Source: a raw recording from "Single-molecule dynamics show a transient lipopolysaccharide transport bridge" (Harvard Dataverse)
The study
One dye-labelled subunit of the LPS transport machine (LptA, B, C, D or E), which carries LPS from the inner to the outer membrane, is followed by TIRF microscopy in bacteria inferred to be live Escherichia coli. Some sets add induced LptC variants or LpxC inhibition, with controls.

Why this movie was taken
It is one of many recordings in an arabinose series (labels 0, 1, 5, 15, 30; concentrations unknown) inducing LptC(G153R), a mutant with disrupted LptA binding; this one is dose 5. Yellow to white: labelled LptC, inner-membrane anchored (tag and dye unknown). Blue: cell bodies from one inverted phase-contrast still taken about 55 s earlier, repeated in every frame, possibly offset. TIRF lights only the coverslip side. 150 frames, 0.10 s apart, 0 to 15.2 s, the start of a 51 s recording; 30.7 µm spot-rich crop, 0.080 µm per pixel. Smoothed, static background subtracted, fixed contrast with saturation, no bleach or drift correction. Spots may bleach, blink, leave the lit zone or be dye on the glass. No stimulus during filming; brightness and spot counts are not comparable between movies.

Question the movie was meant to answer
How do individual LptC spots behave, moving or staying put, in cells induced for LptC(G153R) at this dose?

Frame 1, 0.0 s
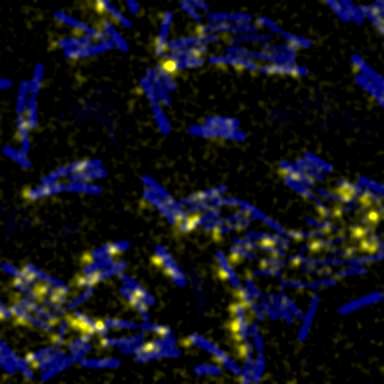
These rod-shaped cells, inferred to be live E. coli, keep their outer leaflet supplied with LPS through a protein bridge. From other work, LptB2FG extracts LPS from the inner membrane using ATP and passes it to LptC, whose single transmembrane helix anchors a periplasmic jellyroll domain (PMC9972910). LptA joins that domain to LptD/E in the outer membrane, forming a continuous slide across the periplasm. LptC(G153R) binds LptA poorly, so induced mutant protein could compete for LptB2FG and leave transporters unbridged. A bridged LptC should be held nearly still by the outer membrane, where proteins hardly move (PMC11912417), whereas an unbridged one should wander in the fluid inner membrane. The movie can test that through LptC motion, although a stationary spot alone would not prove a bridge.

At the start, labelled LptC is distributed unevenly: many cells carry one or a few compact spots, crowded groups carry overlapping patches, and some rods show almost none, probably reflecting uneven labelling or copy number plus what lies within TIRF reach. The isolated central cell, about 3.7 µm long, has a bright spot about a third of the way along and a fainter one about two-thirds along. The earlier still is displaced by about 0.6 µm in the same direction in nearly every group, so LptC that seems to lie beside a rod belongs to that rod. The brightest spots may hold several molecules or be stuck dye. One frame cannot separate mobile from held LptC.

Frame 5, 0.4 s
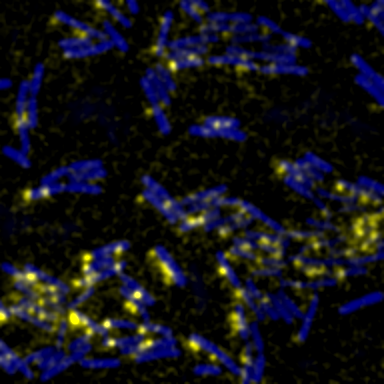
Labelled LptC is already showing two behaviours within 0.4 s. In the isolated central cell, the main concentration shifts from a third of the way along to just past mid-cell, about 1.1 µm in 0.3 s, then spreads into a streak along the cell. In E. coli, a simple single-helix inner-membrane protein diffuses at about 0.2 to 0.4 µm²/s (PMC4276291), which would typically carry it only 0.35 to 0.5 µm along the cell in that time. A fainter concentration already lay farther along, so several mobile molecules changing brightness is at least as likely as one unusually long run. Either fits LptC moving in the inner membrane without a bridge.

In the neighbouring paired cells, one compact LptC spot brightens by 0.2 s and then holds its place, while the patch beside it keeps changing shape. That spot could be LptC held in a bridge, but 0.2 s is too short to exclude slow diffusion or stuck dye. The brightest spot, in the upper group, fades without clearly travelling, probably through bleaching or loss of some of several dyes. Nothing here identifies LptC(G153R) as the cause of mobility.

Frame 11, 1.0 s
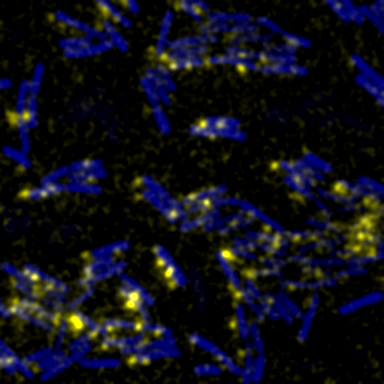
The isolated central cell appears to carry several mobile LptC molecules. Its streak gathers into one intense patch toward one end by 0.6 to 0.7 s, spreads out at 0.8 s, and resolves into three or four spots along the cell by 1.0 s. Such rapid merging and separation fits independent inner-membrane diffusion with chance overlap better than a stable cluster. It also favours reading the earlier shift as several molecules rather than one molecule's journey.

The isolated pair of cells near the upper group, dim at first, gains several LptC spots from 0.7 s and its signal nearly doubles. Several mobile molecules entering TIRF reach would fit, but their near-simultaneous arrival could also mean that the cells settled closer to the glass.

In the paired cells near the central cell, the compact LptC spot I called held stays put through 0.6 s but is lost at 0.7 s, before a brighter patch forms beside it. Release from a bridge, bleaching or movement out of reach could each explain that. By contrast, the intense spot in the lower-left group persists almost in place throughout, so it may be anchored transporters, several dyes together, or stuck dye. A nearby rod's polar spot fades by 0.7 s without a visible path, more like bleaching or blinking than tracked diffusion.

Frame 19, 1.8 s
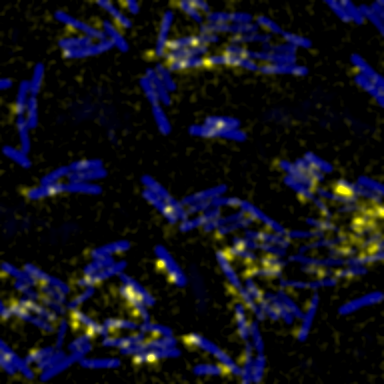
LptC continues to show both fast rearrangement and dwelling. In the isolated central cell, the three spots merge into a streak at 1.1 s, draw together toward one end by 1.4 s, then separate into two compact spots over a micrometre apart by 1.8 s. This repeated regrouping supports several LptC molecules diffusing independently in the inner membrane, though blinking may contribute.

The intense spot in the lower-left group stays bright until 1.3 s, then weakens, leaving dimmer spots nearby by 1.8 s. Its earlier persistence therefore did not mark a permanent hold; bleaching of several dyes or dispersal of clustered LptC could explain the loss.

Elsewhere, LptC near one end of a rod beside the chained cells stays close to the same place throughout, blurring briefly at 1.3 s, and a lower rod's polar spot strengthens by 1.4 s and lingers. Bridge capture is possible for both, but polar confinement or dye recovery could also explain the latter.

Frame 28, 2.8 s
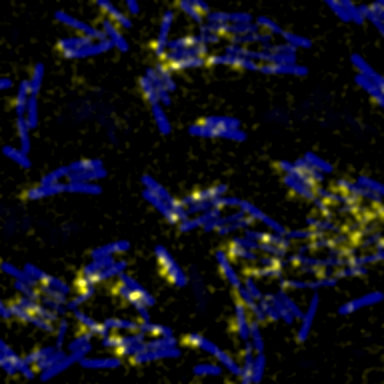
LptC divides again into lasting holds and rapid redistribution. In the upper group, one compact concentration stays within about 0.3 µm from 1.8 to 2.8 s, and in the crowded middle group another holds from about 2.2 to 2.8 s while LptC around it rearranges. Freely diffusing inner-membrane protein would probably have wandered visibly in that time, so bridge capture is plausible, although different molecules passing through in turn could mimic a hold in such dense cells.

The strongest concentration beside the right-hand crowded group dims from 2.1 s and is lost by 2.7 s, without a clear path. Bleaching of several dyes or dispersal of clustered LptC both fit. Elsewhere LptC leaves and returns: the lower rod's polar spot weakens and shifts by 2.6 to 2.7 s but is bright again at 2.8 s, and LptC at the end of the rod beside the chained cells fades from 2.1 s, then reappears within about a micrometre at 2.8 s. Such returns cannot be bleaching alone; mobile LptC coming back to the pole, or blinking, would fit. The isolated central cell's LptC gathers past mid-cell at 2.2 s, then spreads along the cell by 2.7 s, supporting continued diffusion.

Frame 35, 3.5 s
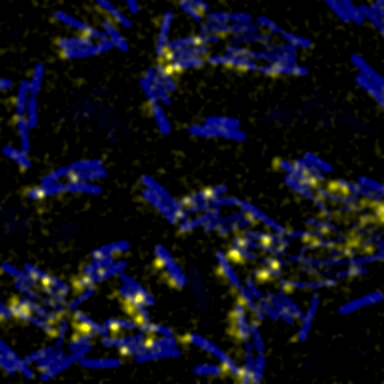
LptC keeps dividing between dwelling and redistribution. In the lower-left group, one intense spot on a short rod stays within about 0.4 µm throughout, dimming briefly at 3.2 s, while LptC in the isolated central cell gathers toward one end at 3.1 s, spreads along the cell by 3.3 s, and is concentrated just the other side of mid-cell, about 1.3 µm away, at 3.5 s. That contrast fits restrained LptC beside freely diffusing inner-membrane LptC. Yet the spot's brightness suggests several dyes, so a cluster, or dye on the glass, could also explain it.

The LptC at the rod end beside the chained cells holds to 3.1 s, then weakens by 3.3 s. Release and movement cannot be told from bleaching here. The small group below the upper cluster also loses LptC signal by 3.2 s, partly recovering by 3.5 s, as blinking or diffusion around the cell beyond TIRF reach would produce.

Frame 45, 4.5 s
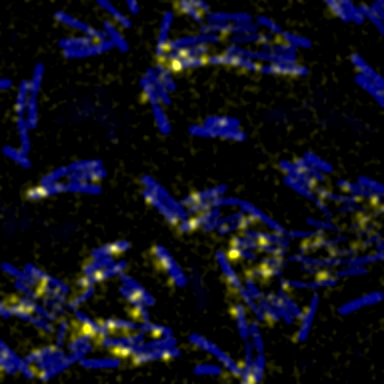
LptC can disappear and come back, which irreversible bleaching cannot explain. In the isolated central cell, two patches gather into one at 3.7 s, stretch along the cell, nearly disappear at 4.0 s, then return within 0.1 s as a compact spot at mid-cell that spreads again after 4.2 s. Mobile inner-membrane LptC circling beyond TIRF reach and back is the likeliest cause, though blinking or rapid blurring is possible. The small group below the upper cluster likewise loses most of its LptC at 3.9 s and regains it at 4.0 s, so its dyes were not all bleached.

Other LptC remains more confined. On the short lower-left rod, the main spot blurs at 3.7 s, re-forms nearby and weakens by 4.5 s; in the middle group, one spot disperses briefly at 4.2 s but is again compact at its former site by 4.5 s. Transient bridge capture, exchange within a cluster, or dye fluctuation fits both. LptC beside one pole of the lower chained rod sharpens at 3.8 s, then is lost by 4.2 s without a traceable exit.

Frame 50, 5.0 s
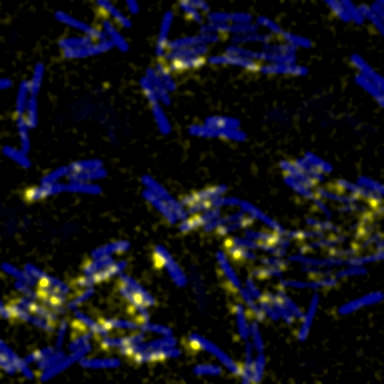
LptC in the isolated central cell changes from spread to concentrated. Its streak contracts by 4.7 s into a compact patch centred about 1.4 µm from one end, short of mid-cell, which stays there and intensifies through 5.0 s. Several mobile molecules converging by chance, or slowing at that place, would fit; bridge capture is possible, but the irregular final shape suggests more than one dye, and 0.3 s is a short dwell.

The lower chained rod regains LptC at the pole emptied earlier, faintly at 4.6 s and strongly by 5.0 s, so its earlier loss need not have been bleaching. Return into TIRF reach, another molecule's arrival or dye recovery could each explain this.

Longer dwelling continues elsewhere. LptC in the small paired cells keeps its place throughout, as does a bright spot on a rod facing the central cell. In the middle group, one intense spot holds to 4.8 s, weakens, then is joined by a second at 5.0 s, more consistent with changing occupancy than with one fixed transporter.

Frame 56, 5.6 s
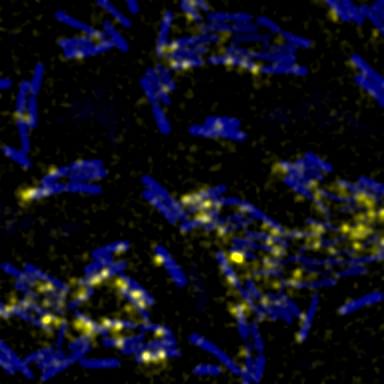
LptC in the isolated central cell has shifted from roaming to a sustained dwell. The patch that formed by 4.7 s tightens into a compact spot by 5.2 s and keeps its place to within about 0.3 µm through 5.6 s, dimming at the end, while the rest of the cell shows little LptC. Its shifts between frames are mostly 0.1 µm or less, whereas a freely diffusing single-helix membrane protein would typically move 0.2 to 0.3 µm along the cell (rates from PMC4276291). Temporary capture, perhaps by a bridge, is therefore more plausible than the chance convergence I suggested. The site is 1.2 to 1.4 µm from the end of the cell, so polar confinement is unlikely, and bleaching or departure of companion molecules could explain the dimming.

On the upper group's lower rod, another LptC spot stays within about 0.2 µm throughout, as bridged LptC should, though blinking dye on the glass could do the same.

On a short lower-left rod, the opposite occurs: concentrated LptC spreads along the cell between 5.1 and 5.2 s, then forms separate patches, as release or separation of overlapping mobile molecules would produce. Beside the right-hand crowded group, one of two bright neighbours fades by 5.4 s while the other holds and intensifies. The lower chained rod abruptly loses most of its polar LptC after 5.1 s, without a traceable path.

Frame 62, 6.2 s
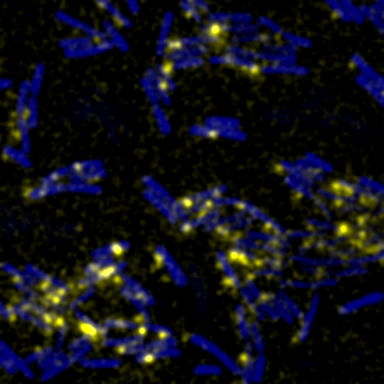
LptC in the isolated central cell is loosening from its dwell without going far. The compact spot dims at 5.7 s as fainter LptC shows nearer the pole, spreads along the cell, regathers at 5.9 s, nearly fades at 6.0 s and ends as a diffuse streak, with its brightest part mostly 0.9 to 1.4 µm from the same end. Diffusion within a restricted region now fits better than the sustained bridge capture I favoured, although brief binding could recur there.

Restrained LptC persists elsewhere. The spot on the upper group's lower rod stays within about 0.1 µm throughout, the tightest hold yet. In the upper part of the lower-left group, a streak condenses by 5.9 s into one intense spot that stays to 6.2 s while elongating, and a nearby rod's polar spot keeps its place and brightens at the end. The long-held spot beside the right-hand crowded group also stays, but broadens by 6.2 s, suggesting more than one emitter.

The upper group also gains a second compact LptC spot from 6.0 s with no traceable approach; entry into TIRF reach, slowing or dye recovery could each explain it.

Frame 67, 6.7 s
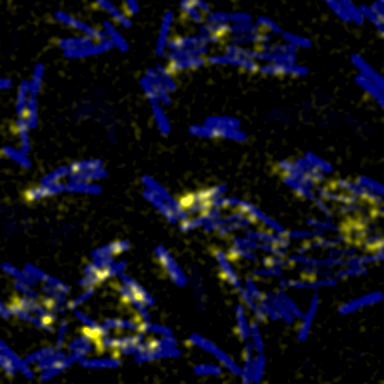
LptC in the isolated central cell is no longer confined to one region. The patch about 1.1 µm from one end fades by 6.3 s as a faint spot already present toward the opposite end strengthens, dominates at 6.4 to 6.5 s, then gives way to a streak back on the first side of mid-cell by 6.7 s. This weakens my restricted-region reading. The sites lie 1.5 to 2 µm apart, so a single membrane protein crossing in 0.2 s would be surprisingly fast; separate molecules entering TIRF reach, slowing or blinking fit better.

Several holds also end or fluctuate, although the spot on the upper group's lower rod keeps its place while dimming. The polar LptC spot on the short rod of the lower-left group stays put but weakens from 6.5 s to a faint streak, as release or stepwise bleaching could produce. The long-held spot beside the right-hand crowded group blurs at 6.4 s, re-forms, then breaks into a diffuse patch by 6.7 s, favouring dispersing molecules over one fixed transporter. In the middle group, one site alternately dims and brightens, then enlarges by 6.7 s, suggesting changing occupancy at a shared location.

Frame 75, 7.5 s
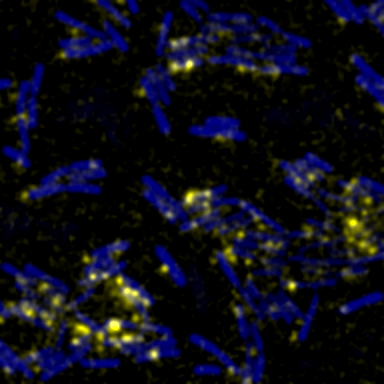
LptC in the isolated central cell almost vanishes, then reappears as what may be a single mobile molecule. Its streak fades to near background by 6.9 s, and at 7.0 s a lone compact spot stands just short of mid-cell. It shifts about half a micrometre along the cell by 7.5 s, briefly with a companion at 7.2 s. From other work, a single-helix inner-membrane protein would typically drift 0.45 to 0.6 µm along the cell in that time (PMC4276291), so ordinary unbridged diffusion explains this and no tether is needed. Entry into TIRF reach or dye recovery could explain the reappearance.

In the lower-left group, an intense patch resolves by 7.1 s into two LptC spots about a micrometre apart. Both stay nearly in place and bright to 7.3 s, then dim by 7.5 s, as bleaching or dispersal of several emitters would produce.

The middle group's brightest LptC disperses by 6.8 s but returns nearby at 7.4 s, again suggesting changing occupancy or dye recovery. LptC also brightens at one end of the upper group and lingers there from 7.2 s.

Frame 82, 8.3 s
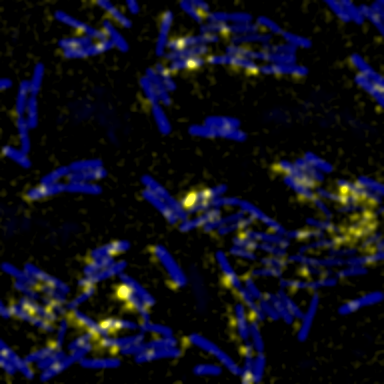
LptC in the isolated central cell again occupies more than one site, so a single slow molecule no longer explains its behaviour. The spot past mid-cell shifts about 0.9 µm toward one end by 7.8 s, then from 8.0 s a second LptC spot appears on the other side of the cell, about 1.2 µm from the opposite end. By 8.3 s LptC lies at both ends, about 3.3 µm apart. The first shift fits inner-membrane diffusion; the second spot probably entered TIRF reach, slowed or regained fluorescence. Both ends have been occupied together for too short a time to show polar confinement.

In the lower-left group, several LptC spots strung along one rod abruptly give way to a single intense spot at 8.2 s, which remains at 8.3 s. Mobile molecules converging by chance would fit, but this is too brief to show bridge capture. The neighbouring bright spot below it weakens from 7.8 s and spreads.

The upper group's lingering LptC sharpens into a spot that keeps nearly the same place, making restraint more plausible there. The middle group's concentration disperses at 7.7 s, re-forms, then elongates from 8.2 s, suggesting several emitters.

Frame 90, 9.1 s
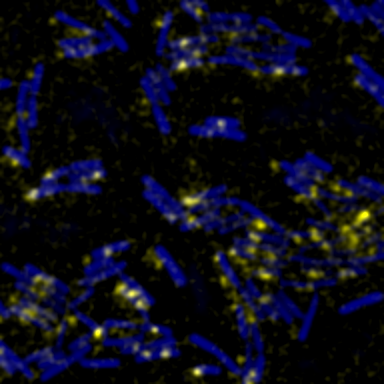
LptC is dispersing and regrouping on the short lower-left rod, so its intense spot was several emitters rather than one captured molecule. The spot weakens at 8.4 s, resolves into two nearly a micrometre apart at 8.6 s, appears as one compact spot again at 8.8 s, then spreads into a row of patches along the rod by 9.1 s. Independent inner-membrane diffusion with chance overlap fits best.

The middle group's brightest LptC concentration fades at 8.6 s but returns compactly at essentially the same site at 9.0 s, then broadens. Repeated occupancy of one favoured site, perhaps a bridge or a confining pole, fits, but so do dye blinking and recovery.

The isolated central cell loses LptC from one end by 8.6 s, leaving a patch at mid-cell that dims and shifts toward the other end by 9.1 s, so occupancy of both ends was temporary. A small, previously dark rod gains an LptC spot near mid-cell at 9.0 to 9.1 s with no visible approach, probably through entry into TIRF reach or dye recovery.

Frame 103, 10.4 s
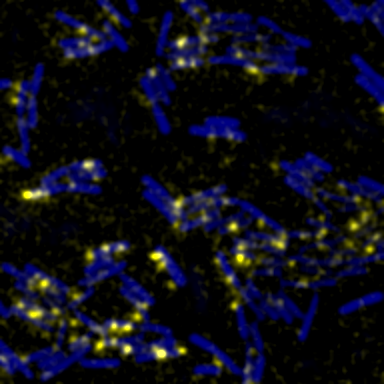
LptC in the isolated central cell now dwells at two places for longer. Faint signal toward both ends at 9.3 s becomes a compact spot near one end by 9.5 s and an intense spot about 0.9 µm from the other end by 9.8 s. Both remain through 10.2 s, about 2.3 µm apart; the first then weakens, while the second stays intense and gains a companion closer to mid-cell. The intense site lies close to where LptC dwelt from 5.0 to 6.2 s, so LptC recurs at a favoured stretch of the cell. Slowing, several molecules meeting, or binding to LptA bridges could each cause that, and polar confinement fits only the spot nearer its end.

On the short lower-left rod, LptC shifts along the cell, gathering near its lower end by 10.0 s and leaving the rest almost empty by 10.4 s. Inner-membrane redistribution fits, although unequal bleaching could contribute.

The middle group's LptC spreads, peaks at another edge at 9.5 s, then disperses, weakening my favoured-site reading there. LptC at the leftmost pole of the curved group stays within about 0.4 µm and intensifies from 10.0 s, so recruitment or dye recovery accompanies its restraint. The small rod's new spot is lost by 9.3 s.

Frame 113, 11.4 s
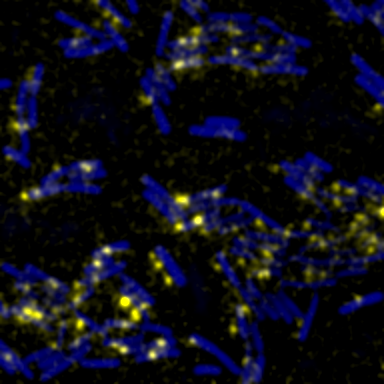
LptC in the short paired rods just below and left of the isolated central cell goes from spread out to held. A diffuse curved streak at 10.6 to 10.7 s resolves into two compact spots by 10.9 s. One intensifies and keeps essentially the same place through 11.4 s, while its neighbour, under a micrometre away, keeps changing shape. Capture by a bridge would fit the steady spot, but its rising brightness suggests that several labelled molecules gathered or a dye recovered.

The opposite happens in the lower-left group, where an intense concentration holds to 10.9 s, then splits into two weaker spots, so that hold contained several emitters. In the isolated central cell, LptC at the long-occupied site stays bright until 11.0 s and then dims in place, while other spots appear near mid-cell and toward the far end by 11.2 s. On the upper group's lower rod, LptC is again held at the site occupied earlier, within about 0.2 µm, then goes dark between 11.0 and 11.2 s, as bleaching, blinking or release would do.

The middle group's LptC blurs and dims by 11.2 s, yet compact spots stand out at 11.4 s, so bleaching alone cannot explain the dimming; fast diffusion followed by slowing, or blinking, could. The curved group's polar LptC shifts along the rod at 10.7 s and again at 11.1 s, returning to the pole between, so it moves about near the pole rather than being rigidly held.

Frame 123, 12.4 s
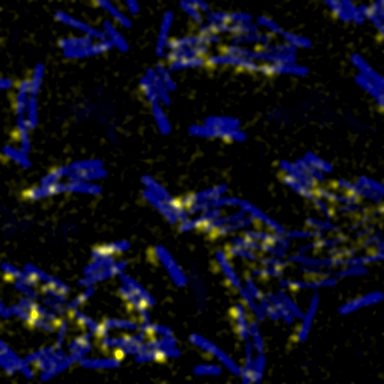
LptC on the short rods below and left of the isolated central cell releases one hold and takes up another. The steady spot spreads into a streak by 11.6 s, so the bridge capture I considered was brief at most. LptC then concentrates more than a micrometre away by 11.9 s and keeps that place to 12.4 s while dimming. Inner-membrane diffusion followed by slowing or transient binding fits, but several emitters and polar confinement could do the same.

In the isolated central cell, a compact spot toward one end blurs by 11.7 s. The dimmer LptC that had stayed about 0.7 µm from the other end is left as a broad patch from 12.1 s, wavering along that part of the cell and fading by 12.4 s, more like confined movement than a rigid bridge.

The middle group's brightest LptC holds to 11.7 s, then fades; a concentration at another edge, lost by 11.6 s, is restored close to its former site at 12.4 s. In the lower-left group, a faint streak sharpens into a bright spot that stays from 12.1 to 12.4 s, too short to establish a bridge.

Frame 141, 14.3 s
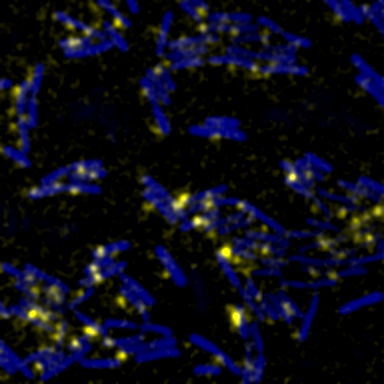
LptC settles into several holds of about a second while other LptC stays mobile. In the isolated central cell, two spots about a micrometre apart near one end at 12.8 s rearrange, leaving LptC towards both ends at 13.4 s. A spot then stays just past mid-cell, within about 0.3 µm, from 13.5 to 14.2 s, before moving slightly onward and dimming by 14.3 s. Because this hold is away from the poles, polar confinement cannot explain it; brief bridge capture or slow diffusion could.

On the paired short rods below and to its left, LptC moves back and forth over about 0.9 µm from 12.8 s, pausing at one place from 13.5 to 13.9 s, while a companion appears only around 14.0 s. That is confined wandering rather than a fixed bridge. A spot at the edge of the right-hand crowded group, beside the tip of the long rod, brightens from 13.4 s and stays within about 0.3 µm, close to a site already occupied at 12.8 s. In the small group above that crowd, another spot keeps to a similarly small area from 12.8 to 14.3 s, apart from one lapse at 13.2 s.

The chained rod's LptC spreads, then concentrates again by 14.3 s near its 12.4 s site. Such recurrence suggests returning or recovering dyes at favoured places rather than one permanently bridged LptC.

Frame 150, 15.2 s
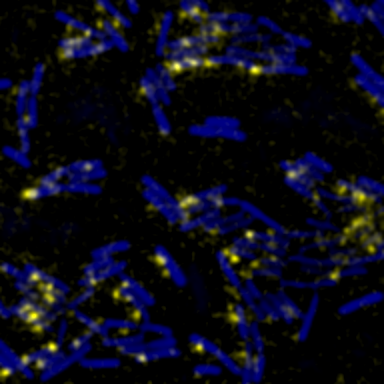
LptC is leaving several of its recent holds, and some come apart as groups rather than as single molecules. In the isolated central cell, the dwell past mid-cell ends: LptC spreads along the cell from 14.5 to 14.9 s, then gathers just on the other side of mid-cell, about a micrometre away, by 15.1 s. This fits renewed inner-membrane diffusion, although exchange between molecules could contribute.

On the paired short rods, one spot intensifies in place until 14.7 s, then breaks into separate spots. The middle group's intense spot also holds to 14.7 s and resolves into two by 14.9 s, so neither was one bridged LptC. The spot at the edge of the right-hand crowded group stays bright to 14.8 s, then is lost from its site by 15.0 s, leaving LptC about a micrometre away that was already there. By contrast, LptC on the upper group's lower rod stays within about 0.2 µm while fluctuating in brightness, at the same site it held from about 4.6 to 6.7 s and again near 10.2 to 11.0 s, the best candidate here for restraint.

Mobile and temporarily held LptC therefore coexist at this dose, but this movie alone cannot attribute either to LptC(G153R).

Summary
LptC sits in the inner membrane with LptB2FG and receives extracted LPS. When LptA links it to LptD/E, the bridge should hold it nearly still; without that link it should diffuse. Over 15.2 s, LptC did both, with no clear overall shift toward either. Signal over the cells fell by roughly a quarter, and by more than half in the isolated central cell, as bleaching would produce.

In that cell, LptC spread, gathered and separated within tenths of a second (0.4 to 1.8 s), and nearly vanished and returned around 4.0 and 6.9 s. It dwelt 1.1 to 1.4 µm from one end from 4.8 to 5.6 s, occupied two places 2.3 µm apart from 9.8 to 10.2 s, and paused just past mid-cell from 13.5 to 14.2 s. These changes fit several mobile molecules slowing or pausing at times.

Crowded groups kept concentrations in place for about a second, but many split or re-formed, as in the lower-left group at 8.6 to 8.8 s and the middle group at 14.9 s. Those holds contained several emitters. The tightest hold was on the upper group's lower rod, where LptC stayed within about 0.2 µm from about 4.6 to 6.7 s.

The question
Partly. At this dose, LptC spots show both behaviours. Rapid rearrangement in the isolated central cell (0.4 to 1.8 s, 3.7 to 4.2 s) is best explained by inner-membrane diffusion; the half-micrometre drift of its lone spot from 7.0 to 7.5 s matches rates known for a simple inner-membrane protein (PMC4276291). The best candidate for restraint is the site on the upper group's lower rod, lit from about 4.6 to 6.7, 10.2 to 11.0 and 14.5 to 15.2 s.

Most holds lasted about a second, a few two to four, and no site stayed lit throughout, which argues against permanently lit dye on the glass. Other recordings, including an uninduced one, do contain spots lit for the full 15 s. Overlap, blinking and bleaching still prevent clean tracks, so the movie gives no mobile fraction or bridge lifetime. One uninduced recording rearranges at about the same pace (pattern correlation about 0.25 after 0.5 s, against 0.27 here), so this motion alone is not a sign of LptC(G153R). A real comparison needs tracks from many recordings at every dose.

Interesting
1. LptC recurs at particular places. The leftmost pole of the curved group is lit for about three-quarters of the movie, and the upper group's lower rod is lit at one site three times. In the isolated central cell the most used stretch is about 1.5 µm from one end, so a polar preference is not general. Polar confinement, favoured bridge sites or one recovering dye are possible; LptD is reported to be clustered in the outer membrane (PMC11912417). Recurrence is fairly sure, its cause is not. Sparse labelling with a pole marker and LptD in a second channel would test it.

2. LptC signal is very uneven between cells: the lone rod at the edge of the right-hand crowd stays almost dark while neighbours carry many spots. It also changes quickly, as in the isolated pair of cells near the upper group, which nearly doubled in signal by 0.8 s and was dim again by 2.0 s. Expression, labelling or cell contact with the glass could cause this. A total-LptC stain and whole-cell imaging would separate these.

3. Some concentrations disperse and return close to the same site, as in the middle group at 8.6 and 9.0 s. Molecules may exchange at shared sites, but blinking is equally possible. Two-colour sparse LptC labelling and fixed-cell controls could distinguish them.

